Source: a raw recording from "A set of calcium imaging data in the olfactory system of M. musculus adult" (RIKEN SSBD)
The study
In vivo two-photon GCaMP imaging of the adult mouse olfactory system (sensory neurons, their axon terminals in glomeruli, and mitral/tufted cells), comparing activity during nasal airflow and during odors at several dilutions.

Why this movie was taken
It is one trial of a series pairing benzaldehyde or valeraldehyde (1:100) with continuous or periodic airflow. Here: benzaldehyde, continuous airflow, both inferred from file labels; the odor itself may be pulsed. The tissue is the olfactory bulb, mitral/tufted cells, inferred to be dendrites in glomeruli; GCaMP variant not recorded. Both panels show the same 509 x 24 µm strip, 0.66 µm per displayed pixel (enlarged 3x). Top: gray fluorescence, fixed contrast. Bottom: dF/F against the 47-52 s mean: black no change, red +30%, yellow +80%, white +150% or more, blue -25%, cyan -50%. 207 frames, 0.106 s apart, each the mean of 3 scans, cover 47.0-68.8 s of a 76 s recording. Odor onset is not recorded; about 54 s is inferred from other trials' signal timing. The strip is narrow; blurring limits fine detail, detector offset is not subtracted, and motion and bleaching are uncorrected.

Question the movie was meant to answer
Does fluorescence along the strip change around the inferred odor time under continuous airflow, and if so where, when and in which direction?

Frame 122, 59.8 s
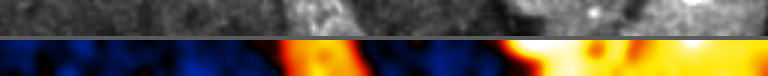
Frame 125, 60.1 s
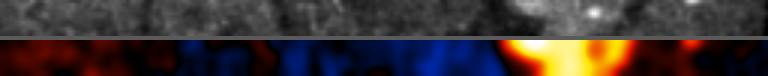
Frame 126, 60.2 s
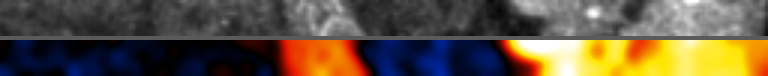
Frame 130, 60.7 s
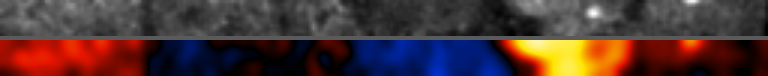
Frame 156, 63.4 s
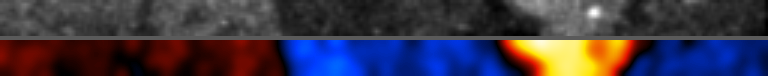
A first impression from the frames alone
Gap glomerulus climbs back to a high plateau after the last burst, with no further burst in its neighbours. Seen: the gap sags to about 70-75% at 60.0 and 60.7 s. It is already back above 90% at 60.1 s, before the neighbouring bursts restart. After the last trough at 60.7 s it rises again to about 90% by 61.3 s, while both pulse-following glomeruli drop below baseline. Inference: the plateau is not a sum of decaying pulse responses. Something maintains it, and the troughs may be brief suppressions after each burst rather than pauses in drive. Candidates are a self-sustaining mitral/tufted state (dendritic glutamate spillover, external tufted cells) interrupted by inhibition, or lingering odor at a sensitive receptor that is modulated by the flow change of each pulse. The earlier notes treat the troughs as input or excitation outlasting each pulse and do not explain this upturn.

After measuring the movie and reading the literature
Odor spot stays lit after pulses stop
In one patch of a mouse's smell center, in all three benzaldehyde recordings examined, activity dipped after the last odor-evoked burst and then climbed back within about half a second to a high level that faded only over many seconds, while its two pulse-following neighbors fell below where they started; the cause was not tested.

What is missing comes first: the cause was not tested, because sensory terminals, glutamate, inhibition and the odor itself were not measured. The test that the upturn precedes every next burst was run and failed (10 of 27 intervals).

What is seen is solid, for one glomerulus. It is nearly silent until benzaldehyde arrives, then bursts ten times at about 0.6 s. After the tenth burst it falls to 0.286 (60.55 s) and climbs to about 0.35 by 61 s, with no eleventh burst in the strip. Its two pulse-following neighbours decay smoothly to about half their baseline or less. The upturn is about ten times frame noise and occurs in 3 of 3 benzaldehyde movies. In 3 of 3 valeraldehyde movies the glomerulus responds weakly and has no comparable plateau.

It is not glow from neighbours, which leak almost nothing before odor; subtracting a generous leak leaves it intact, and so does ignoring the display gamma. Frame averaging and blur could soften a trough but not create this rise. Large motion is excluded, a small local shift is not.

A calcium signal that falls and then rises needs drive to drop and return. Drive at the late troughs is about a fifth of its plateau value with the neighbours' decay time, about 60% with a faster one. A dip-free model with adaptation and a slow tail predicts steady decline; adding a dip after each pulse improves all three movies, at the cost of extra parameters and an imperfect trough.

Evidence against a simple reading: early bursts show no climb-back; the periodic-airflow movie shows it only after the train and later (0.53 s after the peak, against 0.21 s), as an offset response might; the right side lacks it in two of three movies; and over the whole glomerulus it is smaller. A faint airflow-rate ripple on the periodic plateau (about 5%) is compatible with lingering odor, which remains the simplest source of the sustained level.

The nearest opened paper, PMC6597857, already reports multiphasic mitral/tufted responses and excitation outlasting sensory input and the interval between inhalations. What is left is the recovery to a plateau after a pulse train, in one glomerulus. The source paper could not be found and may plot it. Decisive tests: image sensory terminals there with a measured odor trace, and vary pulse number and spacing.

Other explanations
1. Lingering odor or prolonged sensory input for the plateau. For: odor-specific, slow tail; in 115 a weak ripple at the airflow rate survives (0.012, the largest in its spectrum, about 5% of plateau) against 0.0024 before odor. Against: nothing decisive; sensory terminals not imaged. It still needs a dip. 55%.

2. Self-sustained mitral/tufted or external tufted activity. For: excitation outlasting sensory input is published (PMC6597857). Against: no direct test; the 115 ripple mildly favours rival 1. 25%.

3. Offset response or release from lateral inhibition. For: G1 also rises above baseline at offset (0.273 vs 0.175); in 115 the rise comes only after the train, 0.53 s after the last peak rather than 0.21 s; OFF responses known in juxtaglomerular cells (PMC3578271). Against: in 112/113 the same rise begins after late bursts during the train. 15%.

4. Scatter from neighbours. Against: pre-odor leakage is tiny, neighbours are falling, and leak subtraction leaves the upturn. <3% for the upturn; may contribute on the right side.

5. Unseen eleventh odor or flow pulse. Against: pulse-following neighbours decay smoothly; the gap holds a plateau. A flow change without odor is not excluded. 4%.

6. Motion, focus or bleaching. Against: stable registration, repeated timing. For: small bright-spot shift (0.9-1.6 displayed px). About 3%.

7. Airflow alone causes pulses and dips. Against: in 115 airflow leaves the gap almost unmodulated before odor. 5%.

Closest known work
Nearest opened: PMC6597857 (passages): two-photon imaging of mitral/tufted cells with artificial inhalation. Same: multiphasic responses; excitation longer than any sensory input, often longer than the 4 s between sniffs, and suggested to shape tonic excitability. Different: passages concern single or averaged inhalations, not offset of a 0.6 s pulse train. Left as new: only the trough-to-plateau recovery after the last pulse, in one glomerulus.

PMC3578271 (passages opened): OFF and inhibited responses in juxtaglomerular neurons. Same: rise at odor offset. Different: other cell types, no pulse train, no return to an earlier plateau in the passages read.

PMC5179112 (opened, only the abstract passage matched): respiration-linked mitral/tufted excitation followed by inhibition. Same: burst then inhibition. Different: optogenetic input timing, no post-odor plateau there.

PMC8275716 (opened, no match for terms) and PMC13646270 (opened, only a reference matched): nothing relevant found.

PMC4254087 and PMC4585128 (openings only, not opened): prolonged mitral bursts; habituation. A paper on odor 'afterimages' recalled from memory was not returned.

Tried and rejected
Rejected as explanations: scatter, saturation and duplicates, black clipping and display gamma, large motion, strict summation and the dip-free model at offset (strict summation less clearly in 115).

Rejected as a claim: that the upturn precedes every next burst (10 of 27; 0 of 9 in 115). Lingering odor was not rejected.

Could data preparation make it? Averaging 3 scans into 0.106 s frames and a 4 um blur can soften a trough but cannot create a rise lasting about four frames and a plateau lasting seconds. Most numbers come from the less-smoothed gray panel. A constant detector offset changes percentages, not direction or timing. The excerpt ends at 68.8 s, so the return to baseline is not seen and the tail constant is extrapolated. The strip shows only 24 um of the glomerulus, so activity outside is unknown. ROI choice matters: the upturn is smaller over the whole glomerulus.

